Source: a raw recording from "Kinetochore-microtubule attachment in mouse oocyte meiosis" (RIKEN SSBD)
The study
The authors ask how attachments between kinetochores and spindle microtubules are regulated in space and time during meiosis I in mouse oocytes, and what part kinases and phosphatases play.

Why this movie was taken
It is one of several recordings of oocytes expressing different regulatory subunits of the phosphatase PP2A (B55, PR72, B56), each fused to three mEGFPs. The subunit here is B55, according to the folder and file names. No drug or other treatment is stated. Left panel: fluorescence, with the B55 fusion in green and H2B-mCherry (chromosomes) in magenta, a maximum projection of 17 confocal planes 1.5 µm apart. Right panel: transmitted light, middle plane only. There are 55 frames, about 15 min apart, from 0 to 809.4 min; the stage at the first frame is not recorded. Scale 0.068 µm per pixel, a field of 30 µm, so only part of the oocyte is seen. The projection loses depth. Images are smoothed, gamma 0.8, with fixed contrast per channel, so weak signal may be mostly background. Bleaching is uncorrected, 4 frames are black, and jumps of the whole field are probably re-centring. The recording was not chosen for its content.

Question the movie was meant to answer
Where is the B55 fusion in the oocyte relative to the chromosomes, and does this change with time?

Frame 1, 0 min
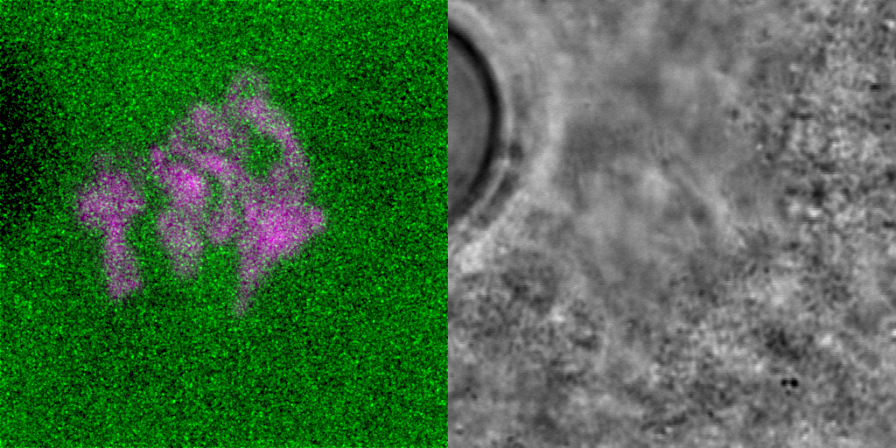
The system is a mouse oocyte in meiosis I, whose homologous chromosomes are held in pairs (bivalents) by chiasmata. After the nuclear envelope breaks down, microtubules build a spindle without centrioles over several hours, and kinetochores capture, lose and correct attachments until homologues can be pulled apart and one set discarded in a polar body. Kinases such as Aurora B/C destabilise attachments, while phosphatases including PP2A oppose them. PP2A's regulatory subunit helps set where it acts: in other work B56 gathers at kinetochores and centromeres, whereas B55 is better known for reversing Cdk1 phosphorylation. This recording asks where B55 resides.

The oocyte is probably in early prometaphase I. H2B-mCherry marks condensed chromosomes as thick, partly overlapping rods and loops spread over about 17 µm, with no metaphase plate. No nuclear outline remains, and granular organelles are sparse around the chromosomes, which fits a former nuclear region or a forming spindle, though microtubules are unlabelled. The B55 fusion fills the cytoplasm and the spaces between chromosomes, with no kinetochore-like spots or clear chromosomal enrichment; projection could hide weak local pools. The smooth, sharp-edged sphere beside the chromosomes, where the fusion signal drops, is possibly an oil droplet left by injection.

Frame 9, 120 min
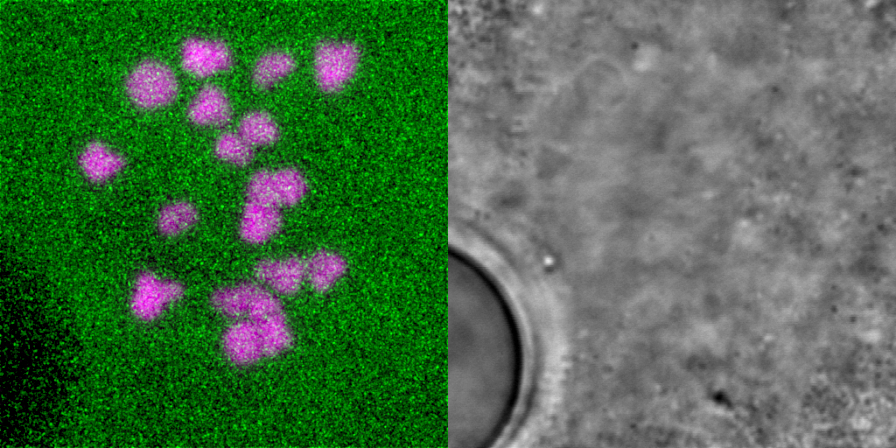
The oocyte is moving through prometaphase I: its bivalents shorten, separate and are carried apart, but do not yet align. The H2B-marked rods and loops first draw into a tighter group by 15 min, then by 45 min have become mostly distinct, compact bodies 2–3 µm across, roughly the number expected for 20 bivalents with some overlap. Condensin-driven compaction is the likely cause of the shortening. Spreading is fastest between 15 and 45 min, then slows; by 120 min they span about 22 µm with no plate.

In other work on mouse oocytes, microtubules and motors push chromosomes outward as the acentriolar spindle assembles, before stable end-on attachments form. That probably drives the spread here, and the widening granule-poor zone around the chromosomes fits a growing microtubule mass. Scattered bivalents do not reveal their attachment state.

The B55 fusion stays diffuse, without visible kinetochore spots, so this reorganisation needs no obvious B55 recruitment to chromosomes. Its cytoplasmic level does change: it rises by roughly a quarter to a third by 60 min, then returns to its starting level by 120 min. Continued synthesis overtaken by protein loss or bleaching could explain this.

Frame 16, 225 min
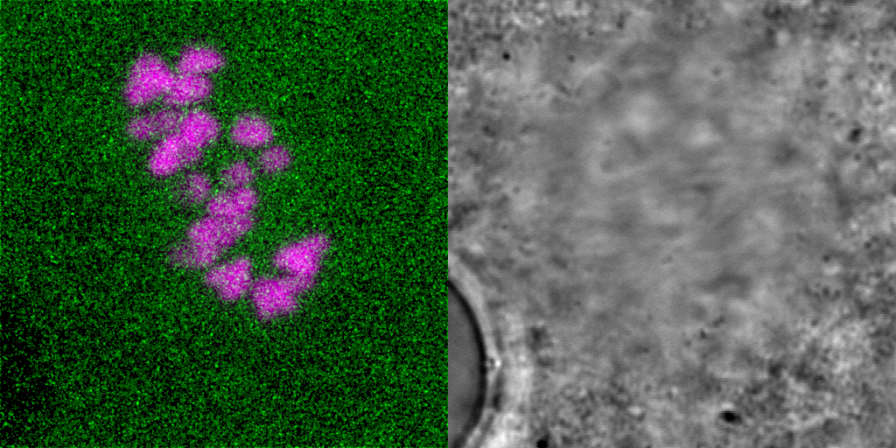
The bivalents are now congressing: the scattered chromosomes gather into a belt, a loose forerunner of the metaphase I plate. Gathering is fastest early. By 150 min most bivalents lie in one band with a single clear outlier, and by 180 min no such outlier remains and the band is roughly 5 µm wide and 20 µm long. It then loosens and tilts, staying irregular at 225 min, so alignment is not settled; spindle rotation could also alter its apparent width.

Several bivalents lengthen across the band, consistent with their two homologous kinetochores being pulled toward opposite poles while chiasmata resist. Faint streaks running across the band in transmitted light suggest a bipolar spindle. Motors on chromosome arms and lateral microtubule contacts can also cause congression, so alignment does not prove correct end-on attachment.

The B55 fusion remains diffuse, without chromosomal or kinetochore enrichment. Its overall dimming could be bleaching or protein loss.

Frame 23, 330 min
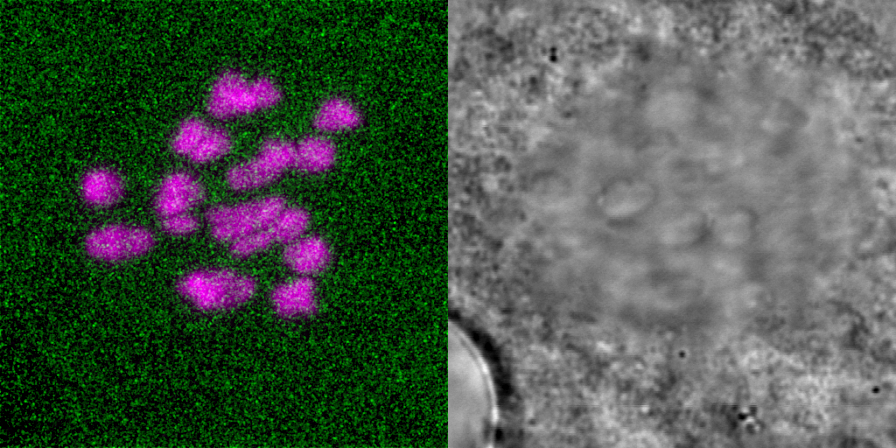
The bivalents lose their belt-like arrangement, so the congression seen earlier was not a stable metaphase plate. The belt holds until about 270 min. By 300 min one compact chromosome body lies apart on one side, and by 330 min the bodies are dispersed over about 19 by 17 µm, with two out on that side.

Unstable or changing kinetochore attachments, with unbalanced pulling and pushing, probably cause this. In other work, mouse oocytes make and correct attachments repeatedly during meiosis I. Spindle tilt could also open a flat plate into a broad disc, and the altered focus of the neighbouring sphere makes it plausible. However, several bodies remain elongated roughly across the former belt, so tilt alone fits poorly. No two separating sets appear, which argues against anaphase I. Some compact bodies could be separated homologues, but bivalents seen end-on look similar.

The B55 fusion dims further yet stays diffuse, giving no sign of recruitment to chromosomes as alignment fails.

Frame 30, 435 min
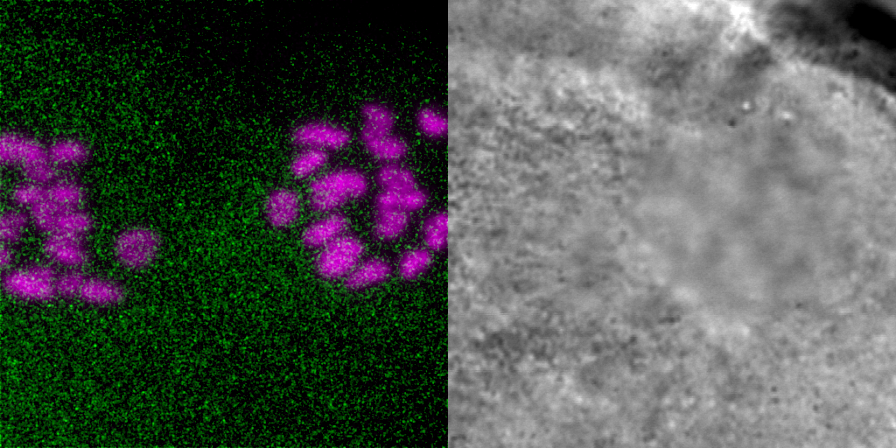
The oocyte has entered anaphase I: homologues have parted into two chromosome sets, with centres at least about 20 µm apart. Before this, the lateral outlier joins the group by 390 min and most bivalents lengthen along one axis, as if stretched between opposite poles, but they never form a tight plate. Separation itself is abrupt, completed to this distance between 420 and 435 min. That speed fits separase cutting arm cohesin, so chiasmata release together, followed by spindle elongation. One body trails each set on its inner side, possibly from delayed release or faulty attachment.

One set now lies in a granule-poor zone beneath the oocyte surface, so the spindle has probably reached the cortex. The surface is notched between the two sets, and the B55-filled cytoplasm narrows there, so furrowing has probably begun on at least one flank; no finished polar body is clear. Anaphase at about 7 h supports the early prometaphase start.

The B55 fusion stays diffuse, without enrichment on or between the sets. It fades toward the surface, probably because less cytoplasm lies there. Any B55 role in reversing Cdk1 phosphorylation now would not need visible chromosome binding.

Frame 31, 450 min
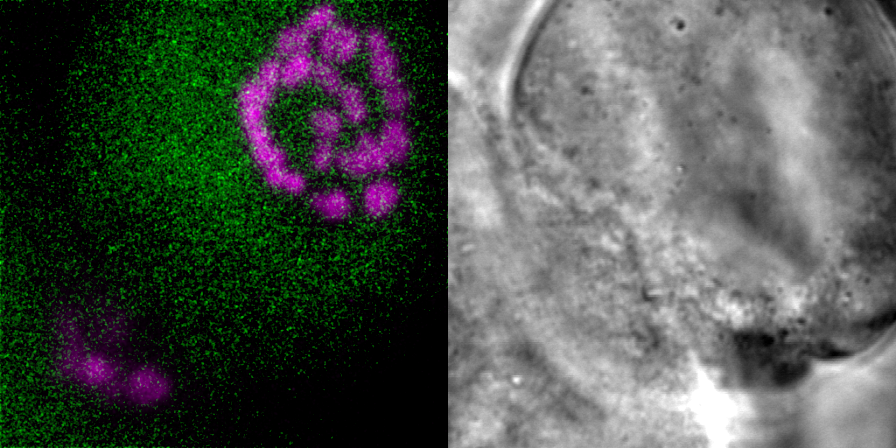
The oocyte is extruding its first polar body, the very unequal division that discards one set of homologues. One set now lies inside a rounded, smooth-edged bulge roughly 25 µm wide. Granular cytoplasm lines the bulge's base, and the other set remains beyond it on the oocyte side. In other work, Cdk1 inactivation at anaphase drives the spindle into the cortex and makes it protrude [PMC6168559], and a contractile ring then closes across the anaphase spindle; that probably shapes this bulge, though neither actin nor the ring is labelled. The B55 signal falls steeply across the base, to about a quarter or less of its level in the bulge, then rises again in the oocyte. It stays above the level outside the cell, so furrowing is well advanced but complete cytokinesis is not shown.

Chromosomes in the bulge have drawn into a hollow, ring-like arrangement about 11–13 µm across, plausibly a segregated set seen partly face-on around the spindle. The retained set is faint and incomplete, probably partly outside the imaged depth, so equal segregation and the fate of the trailing bodies cannot be judged.

The B55 fusion fills the bulge beside the chromosomes, so it is partitioned with the cytoplasm. Its local brightness probably reflects cytoplasmic thickness, and it remains unenriched on chromosomes.

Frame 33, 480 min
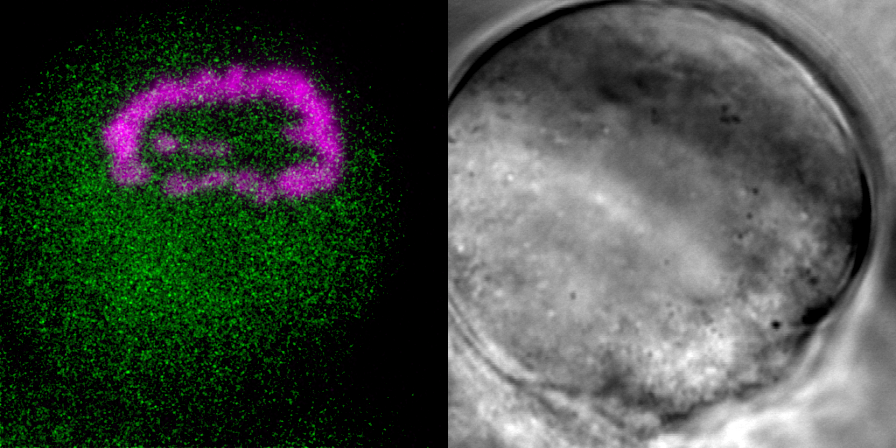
The extruded chromosome set is consolidating, as expected in telophase I, while the bulge probably rounds off into a very large first polar body. By 465 min many of the separate chromosome bodies have merged along one side of the ring, and by 480 min the H2B signal forms a nearly continuous, flattened ring about 16 by 9 µm, with a thin strand inside. Tight packing of neighbouring chromosomes around the outside of residual spindle microtubules could produce this, although tilting of the ring would also change its outline. No nucleus is evident; in other work, oocytes pass from meiosis I to II without rebuilding one.

The bulge is now close to 30 µm across, with a smooth outline visible around much of it and granules still gathered at its base. Furrowing has probably advanced, but closure is not shown. The retained set is now outside the field, so its arrangement is unknown.

The B55 fusion fills the cytoplasm on the base side of the ring and its interior, still without enrichment on chromosomes.

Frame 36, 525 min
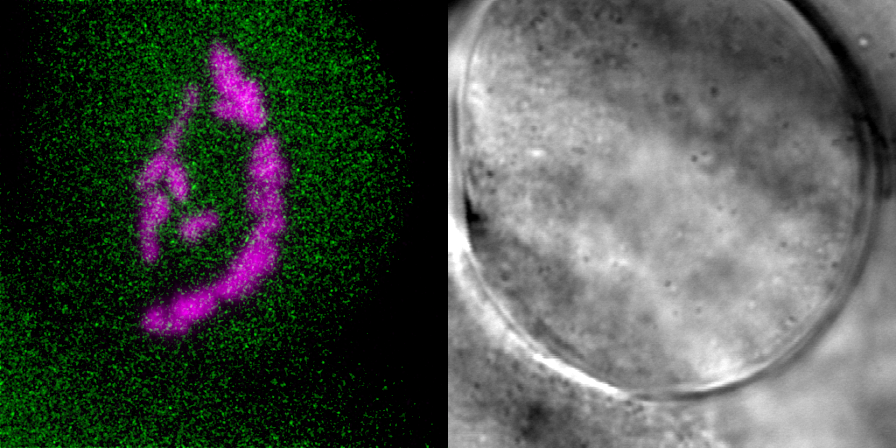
The bulge is now nearly or fully cut off as an unusually large first polar body, and its chromosomes are rearranging rather than compacting. By 495 min a smooth edge already runs along the former granular base, and by 510 min a zone of B55 signal close to the outside level separates the bulge from the oocyte cytoplasm. Furrowing has therefore probably advanced around the division site, though a narrow bridge outside the middle plane could remain.

The H2B-marked ring tilts by 495 min, opens and breaks into segments by 510 min, when it spans about 23 by 13 µm, then draws in to about 19 by 10 µm by 525 min, with one short body inside. This corrects my 480 min reading of steady consolidation. Rotation of the polar body or its spindle explains the tilt; the gaps suggest chromosomes loosening around remodelling microtubules, which are unlabelled. They stay condensed, with no nucleus evident.

The B55 fusion fills the ring's interior as well as the surrounding cytoplasm, without chromosomal enrichment.

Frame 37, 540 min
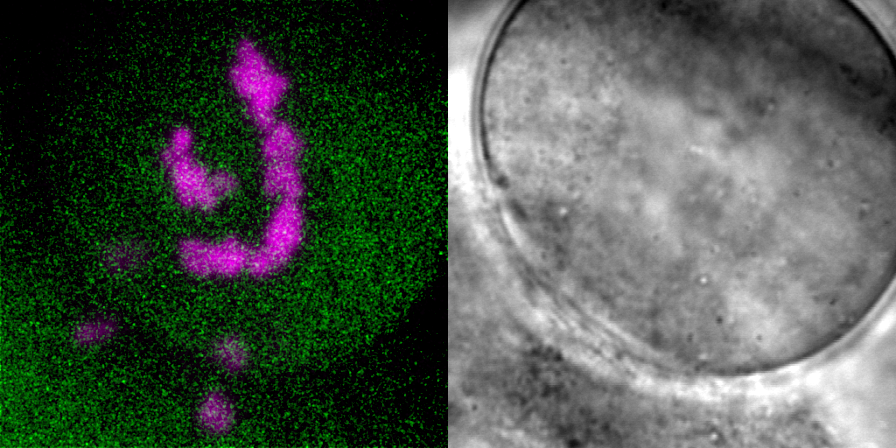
The polar body's chromosomes are drawing together again, still condensed and with no nucleus evident. The H2B-marked ring, open at 525 min, is now a continuous hooked chain about 16 µm long plus a separate short segment. The segment's thin upper strand is gone and the inner body has probably joined it. Shrinking or reorganising of residual microtubules could cause this, though rotation also foreshortens the outline.

Four faint, separate H2B bodies appear toward the oocyte. Two lie outside the polar body's edge, which favours retained chromosomes coming within the imaged depth; the field shift alone does not explain them. The two overlapping the edge could be retained chromosomes beneath the polar body or ones left near the division site. If all are retained, that set is at least partly dispersed over about 10 µm, perhaps beginning meiosis II spindle assembly, but it may be incomplete.

The B55 fusion is strongest in the oocyte cytoplasm and stays unenriched on either chromosome group.

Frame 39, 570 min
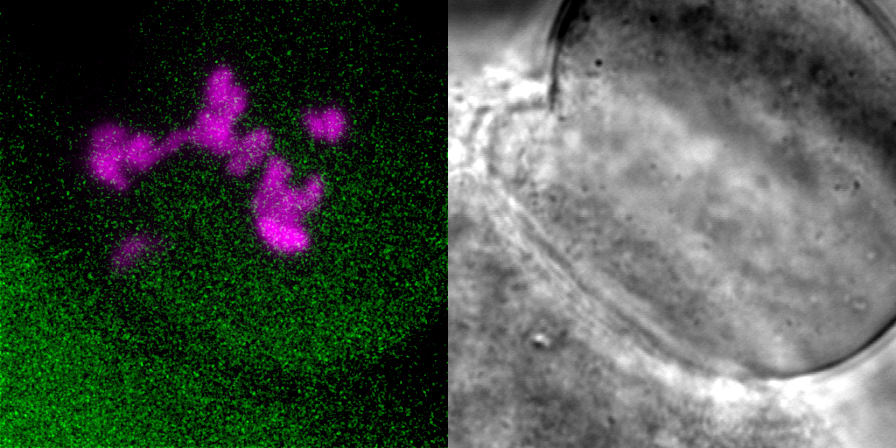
The polar body's chromosomes have broken from their hooked chain into clumps and partly rejoined, so the drawing together I described at 540 min was not lasting consolidation. At 555 min they form several clusters and small bodies; by 570 min most are linked in an irregular chain about 17 µm across, with a thin strand joining two clumps and one body apart. Unstable microtubules could push and pull them without holding a spindle shape, while touching or stretched chromosome arms could make the strand. Rotation alone poorly explains new gaps and links. They remain condensed, without an evident nucleus.

The polar body surface notches by 555 min, then a pocket about 5 µm wide protrudes beside it, close to one chromosome clump. This could be a bleb or a chromatin-induced cortical response; actin is unlabelled.

Only one faint H2B body remains near the oocyte boundary, so the retained set's state stays unresolved. The B55 fusion remains diffuse and unenriched on chromosomes, but the two cells now diverge: it fades by nearly half around the polar body's chromosomes while brightening in the oocyte. Protein loss in the polar body and new synthesis in the oocyte could do this, though a changing imaged depth may add to it.

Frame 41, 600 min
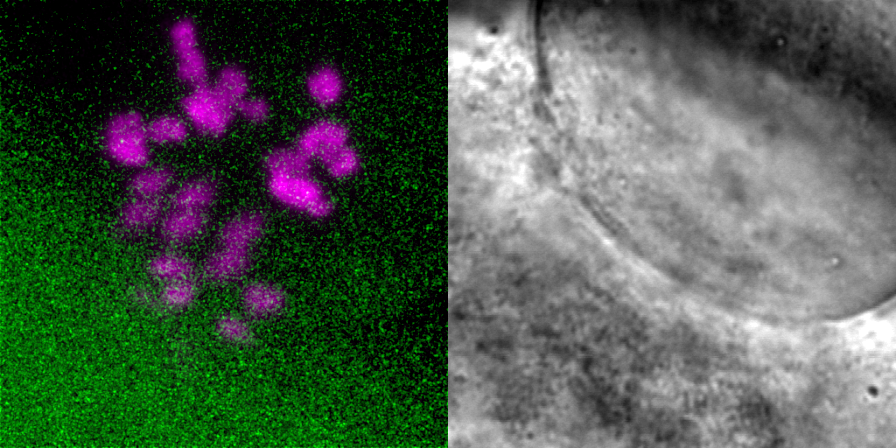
The oocyte's retained chromosomes are now in view and probably assembling a meiosis II arrangement, nearly 3 h after anaphase. By 585 min about ten faint, condensed H2B bodies lie apart across roughly 14 by 12 µm beside and across the polar body's edge. A changed imaging depth probably exposed them, so their sudden appearance is not movement. By 600 min they lie in a looser band about 13 by 9 µm along that boundary, some elongated or overlapping. New spindle microtubules could be gathering sister-chromatid pairs, although rotation or a partly imaged set could also narrow the group. This supports the dispersed retained set suggested at 540 min; bodies inside the edge probably lie beneath the polar body.

The polar body's chain breaks further: its thin strand is lost and one clump opens into a hook. The surface pocket is no longer evident, having collapsed or left the focal plane.

The B55 fusion is strongest in the oocyte cytoplasm, without enrichment on either chromosome set.

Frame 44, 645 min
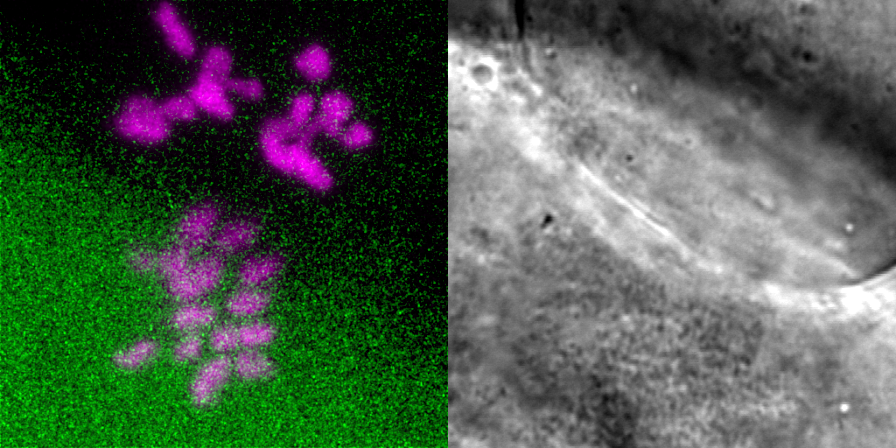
The oocyte's retained chromosomes do not settle into a meiosis II plate: by 615 min the loose band I described at 600 min has opened into a broader cluster, so it was not lasting alignment. Its H2B-marked bodies become more distinct by 630 min, when about 15 compact, oval bodies are countable, nearer the 20 sister-chromatid pairs expected. By 645 min they span about 13 by 11 µm, some overlapping again. Some of the increase is probably a change in imaged depth, and rotation could broaden the band, but changing neighbours suggest real rearrangement, perhaps by a meiosis II spindle still assembling and correcting attachments.

Most of this set now lies on the oocyte side of the boundary, clear of the polar body's chromosomes. Those keep nearly the same clumps, apart from further opening of one hook, so forces there are probably weaker than before.

The B55 fusion remains diffuse and strongest in the oocyte cytoplasm, without chromosomal enrichment.

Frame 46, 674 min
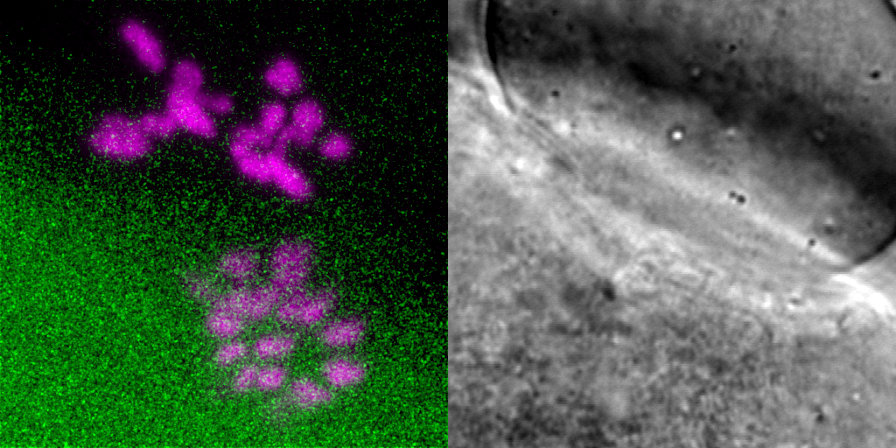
The oocyte's retained chromosomes are still rearranging in a prometaphase II-like state, with no plate. Over 30 min the H2B-marked cluster shifts about 6–7 µm along the boundary relative to the polar body's chromosomes, in both intervals. Its bodies first separate into roughly parallel ovals by 660 min; by 674 min the outlying body has probably rejoined, and about 12–15 bodies form a rounder cluster about 12 µm across, with gaps inside. Unstable kinetochore attachments in an assembling spindle could drive the changes in neighbours. The joint shift suggests the whole set moves together, perhaps with its spindle or the cortex, although the polar body rolling over the oocyte could also produce it.

The polar body's chromosomes keep nearly the same clumps and stay condensed, which supports weaker forces there.

The B55 fusion remains diffuse in the oocyte and unenriched on either set. It stays near background around the polar body's chromosomes, whose H2B remains bright, so the imaged planes do include that chromatin. Thin cytoplasm alone is therefore an unlikely reason. Because the oocyte, under the same illumination, keeps a strong signal, the polar body has probably lost the fusion through degradation or bleaching without resupply.

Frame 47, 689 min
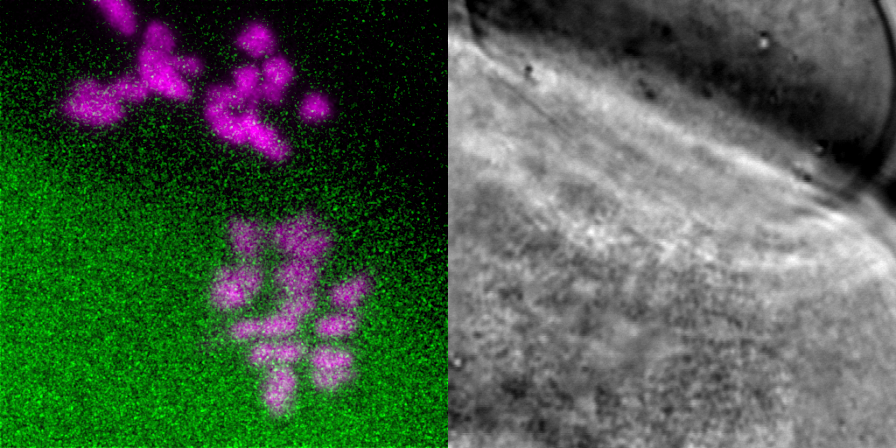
The oocyte's retained chromosomes are still in a prometaphase II-like state, about 4 h after anaphase: neighbours shuffle, but no plate forms. The rounder H2B-marked cluster becomes a looser group of about 11–13 resolvable bodies, roughly 11 by 14 µm. Its inner gap is replaced by a cleft separating several bodies on one flank, while some others overlap or lengthen. An assembling spindle with changing attachments could cause this, though tilt could also alter the outlines and overlap.

The whole set shifts another 3 µm or so relative to the polar body's chromosomes, mostly along the boundary and at a pace similar to before. The polar body's clumps move together almost rigidly. Its transmitted-light edge also changes position relative to them, so rolling of the polar body or a change in depth is at least as likely as active transport of the retained set.

The B55 fusion stays diffuse in the oocyte, near background in the polar body and unenriched on either set.

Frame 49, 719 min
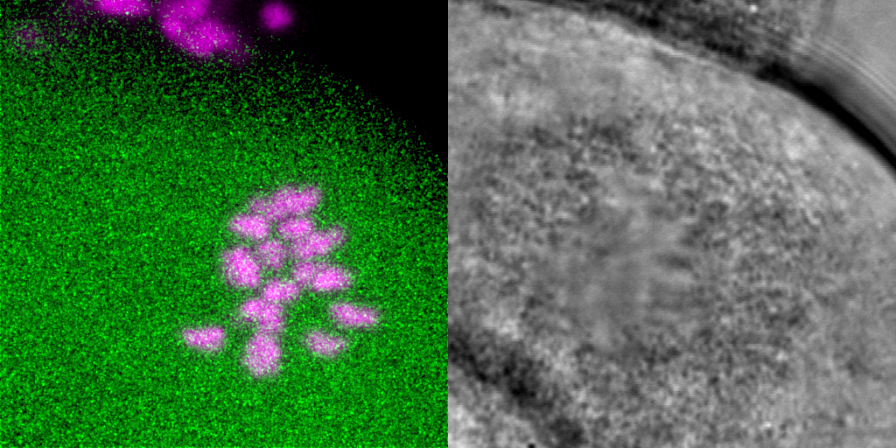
The oocyte's retained chromosomes are probably being organised by a bipolar meiosis II spindle, although they have not reached a tight plate. The set changes modestly by 704 min. By 719 min about 15 H2B-marked bodies form an irregular column roughly 8 µm wide and 13 µm long, with three outliers at its deeper end. Most bodies are elongated across the column in a shared direction, as expected if sister kinetochores are pulled toward opposite poles. That shared direction is already detectable at 704 min, so the sharper view at 719 min makes it clearer and does not mark its onset. The middle plane now shows a granule-poor zone with faint streaks, partly overlapping the column and consistent with spindle microtubules.

The set's nearest edge is now about 9 µm from the polar body's chromosomes, up from about 4 µm. Rolling or the new imaging depth could explain this, and the sharper view, so inward migration is not shown.

The B55 fusion surrounds these chromosomes and looks brighter, probably because more cytoplasm is imaged. Even with sharper chromosomes, it shows no kinetochore-like spots.

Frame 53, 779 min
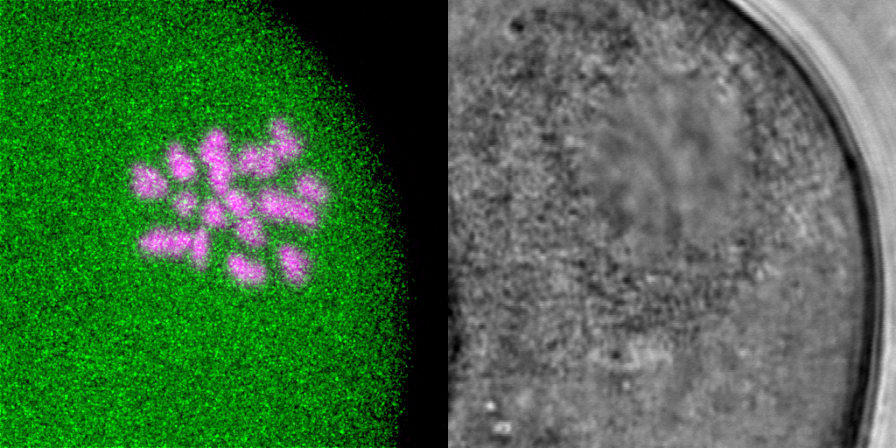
The oocyte's retained chromosomes keep a partly shared orientation but do not tighten into a metaphase II plate, as if a bipolar spindle holds them without balancing them at its middle. Their long axes stay roughly parallel while turning through a diagonal at 749 min to steeper angles by 764–779 min. The nearby oocyte surface turns the same way as the polar body leaves the field, so much of this is probably whole-oocyte rolling.

The set keeps nearly the same size, about 13 µm across, and spreads only slightly along the presumed spindle axis, by about 1 µm. The bodies still lean mostly one way at 779 min, apart from a few neighbours set across the rest. Unstable kinetochore attachments could keep them from one plane, although a spindle tilting toward the viewer would also open the plate. About 18 bodies are now resolvable, near the expected 20 sister-chromatid pairs, with no separating sets to suggest anaphase II. The granule-poor zone around them is rounder and streaked, consistent with a persisting microtubule mass. They remain roughly 5–7 µm from the surface.

The B55 fusion stays diffuse, without chromosomal enrichment.

